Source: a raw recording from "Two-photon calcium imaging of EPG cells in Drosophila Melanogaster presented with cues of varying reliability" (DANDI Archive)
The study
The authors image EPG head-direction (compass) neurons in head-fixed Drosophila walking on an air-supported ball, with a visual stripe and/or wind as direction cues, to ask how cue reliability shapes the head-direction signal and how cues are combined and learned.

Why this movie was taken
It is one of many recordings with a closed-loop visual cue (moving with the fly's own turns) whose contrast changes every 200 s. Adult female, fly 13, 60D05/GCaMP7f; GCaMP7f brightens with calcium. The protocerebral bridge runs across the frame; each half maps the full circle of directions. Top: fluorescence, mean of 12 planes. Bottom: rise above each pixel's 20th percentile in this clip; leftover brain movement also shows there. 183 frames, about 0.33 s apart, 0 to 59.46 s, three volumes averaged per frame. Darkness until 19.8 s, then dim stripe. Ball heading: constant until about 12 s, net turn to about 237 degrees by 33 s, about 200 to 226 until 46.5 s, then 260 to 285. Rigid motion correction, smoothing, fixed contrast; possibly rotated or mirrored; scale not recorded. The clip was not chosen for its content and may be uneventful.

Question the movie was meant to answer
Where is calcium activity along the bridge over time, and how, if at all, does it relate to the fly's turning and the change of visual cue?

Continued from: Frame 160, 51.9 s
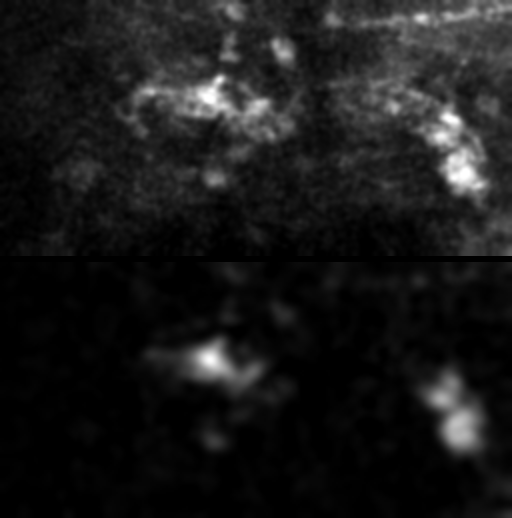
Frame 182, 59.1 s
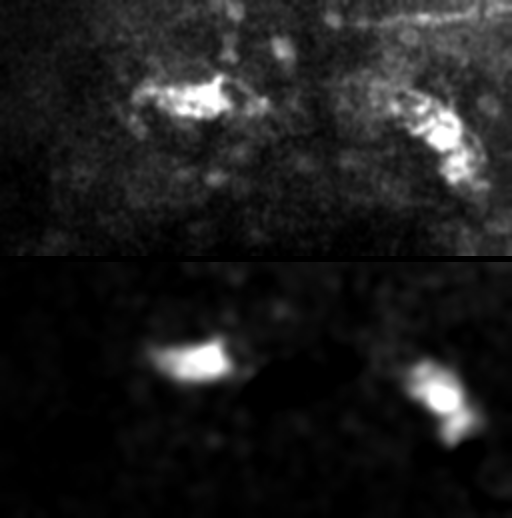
The compass bump fades almost in place, recovers there, then moves forward around the ring. From 51.9 to about 56 s, EPG calcium falls in both halves of the bridge, but the same glomeruli stay weakly active while bridge structure remains visible, so defocus alone is unlikely. By 56.8 to 57.8 s it regains strength with the outermost glomerulus still leading in the half that wrapped. That return of the 51.9 s pattern supports the small slip as real. By 59.1 s the second glomerulus dominates and spreads toward the midline, while the outermost dims; in the other half, the midline-side arm fades and activity spreads outward.

The ball heading stays within about a degree from 52.5 to 55.5 s, so the fly stopped turning, and probably walking, while recurrent excitation, perhaps with help from the dim stripe, held the heading. The recovery at 57 s comes with almost no net turn, so forward walking or arousal may have raised the drive. The bump then advances by less than one glomerulus, and its first 20 degrees come by 58.5 s while the recorded heading is still flat. Drift, or a turn too late or too brief for the heading samples, could explain this. Similar fading and stepping occurred in darkness, so no distinct stripe effect is evident here.

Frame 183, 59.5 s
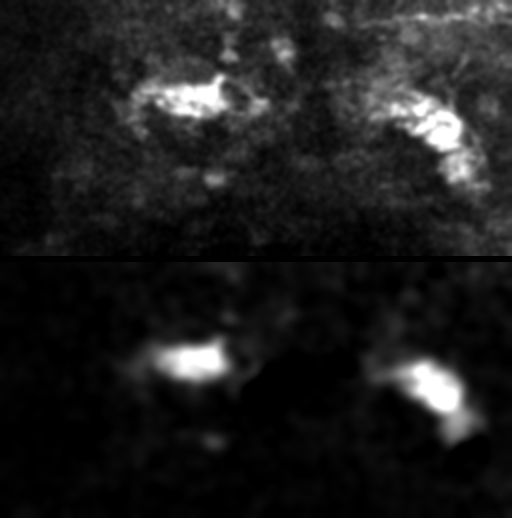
The compass bump keeps sliding forward around the ring in this last third of a second, continuing the advance under way at 59.1 s. In the half that wrapped, the second glomerulus stays strong while its midline-side neighbour brightens sharply and a faint tail extends further toward the midline; the outermost dims but is not yet silent. In the other half, EPG calcium evens out along the active stretch as its outward part strengthens, a weaker matching shift of less than one glomerulus.

PEN drive probably excites the leading EPGs faster than inhibition and GCaMP7f decay clear the trailing ones, though no heading is recorded this late. The probable cell body or neurite that brightens nearby fits this, though a depth shift could add.

The bump now sits where it was around 22 to 23 s, one full circle later, although the fly has turned only about 175 degrees in between. It follows the sense of turning, then, but it moves about twice as far as the fly turns, and the dim stripe has not fixed its offset from heading.

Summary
EPG neurons form a ring network, and their single activity bump appears once in each half of the protocerebral bridge. From other work, PEN neurons shift the bump with turns, recurrent excitation and inhibition sustain it, and ring neurons anchor it to visual cues. Here, in darkness, a weak bump held still, within about 20 degrees, until about 12 s. It then strengthened and advanced by about three glomeruli (150 degrees) by 17.0 s, slipped back briefly at 18.9 s, and was recovering before the stripe appeared at 19.8 s. With the dim stripe on, it kept advancing in uneven steps (23.8 s, 28.1 s) and completed a full circle by 33.3 s. It slipped slightly back, faded to its resting level while the fly stopped turning (35.9 s) and brightened in nearly the same place from 39.5 s. It moved forward until about 45 s, back until 47.4 s, and forward by about two glomeruli at 48.4 to 50.6 s. It faded in place by about 56 s, recovered, and advanced from 57.8 to 59.5 s, one and a half circles from the start.

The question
The movie answers much of it. Two matched areas of calcium activity, half a bridge apart, slide the same way and wrap where each map ends (13 to 14 s, 33.3 s, 43 to 45 s). Bump position follows the fly's turning closely in direction and timing: it moves when the net turn starts, stalls when turning stops (25.2, 35 to 39, 52.5 to 57 s), steps back with recorded counter-turns (34.5, 47.4, 51.9 s), and trails heading by roughly a quarter of a second. It does not follow in size: the bump travels about 1.5 circles while the fly turns about 272 degrees, nearly twice as far, both in darkness and with the dim stripe. Some movements have no recorded turn (18.9 s, 57.8 to 58.5 s). The stripe's onset caused no distinct change, since the recovery had already begun and renewed turning nearly coincided. The dim stripe did not fix the bump's offset from heading in these 40 s; this single clip cannot exclude weaker anchoring.

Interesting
First, the compass seems to overshoot: each full circle of the bump took only about 200 degrees of turning. During still periods it hardly drifted, so a turning drive set too strong seems likelier than free drift. I am fairly sure of the mismatch, which rests on whole patterns returning, but not of its cause; ball calibration could contribute. Comparing bump and heading over longer darkness and bright-stripe blocks in this fly would test it.

Second, the bump dimmed when the fly stopped turning (35.9, 55.5 s), then returned close to where it was, as weak as in the still first 12 s. In other work bump intensity rises with turning speed (PMC5440168). Weak EPG firing probably holds the heading, though the stripe may help. Repeating stops in darkness, with forward speed recorded, would separate these.

Third, the bump often advanced by recruiting leading glomeruli but slipped back mainly by losing them (18.3, 51.9 s). PEN drive may dominate advances, while its withdrawal leaves trailing activity. I am moderately unsure, because depth shifts and GCaMP7f decay could mimic it. Imaging PEN and EPG neurons together during left and right turns would help. The two copies also differed in strength (23.8, 28.1, 45.1 s) yet were nearly equal at 17.0 s, which may only reflect expression and depth along the bridge.

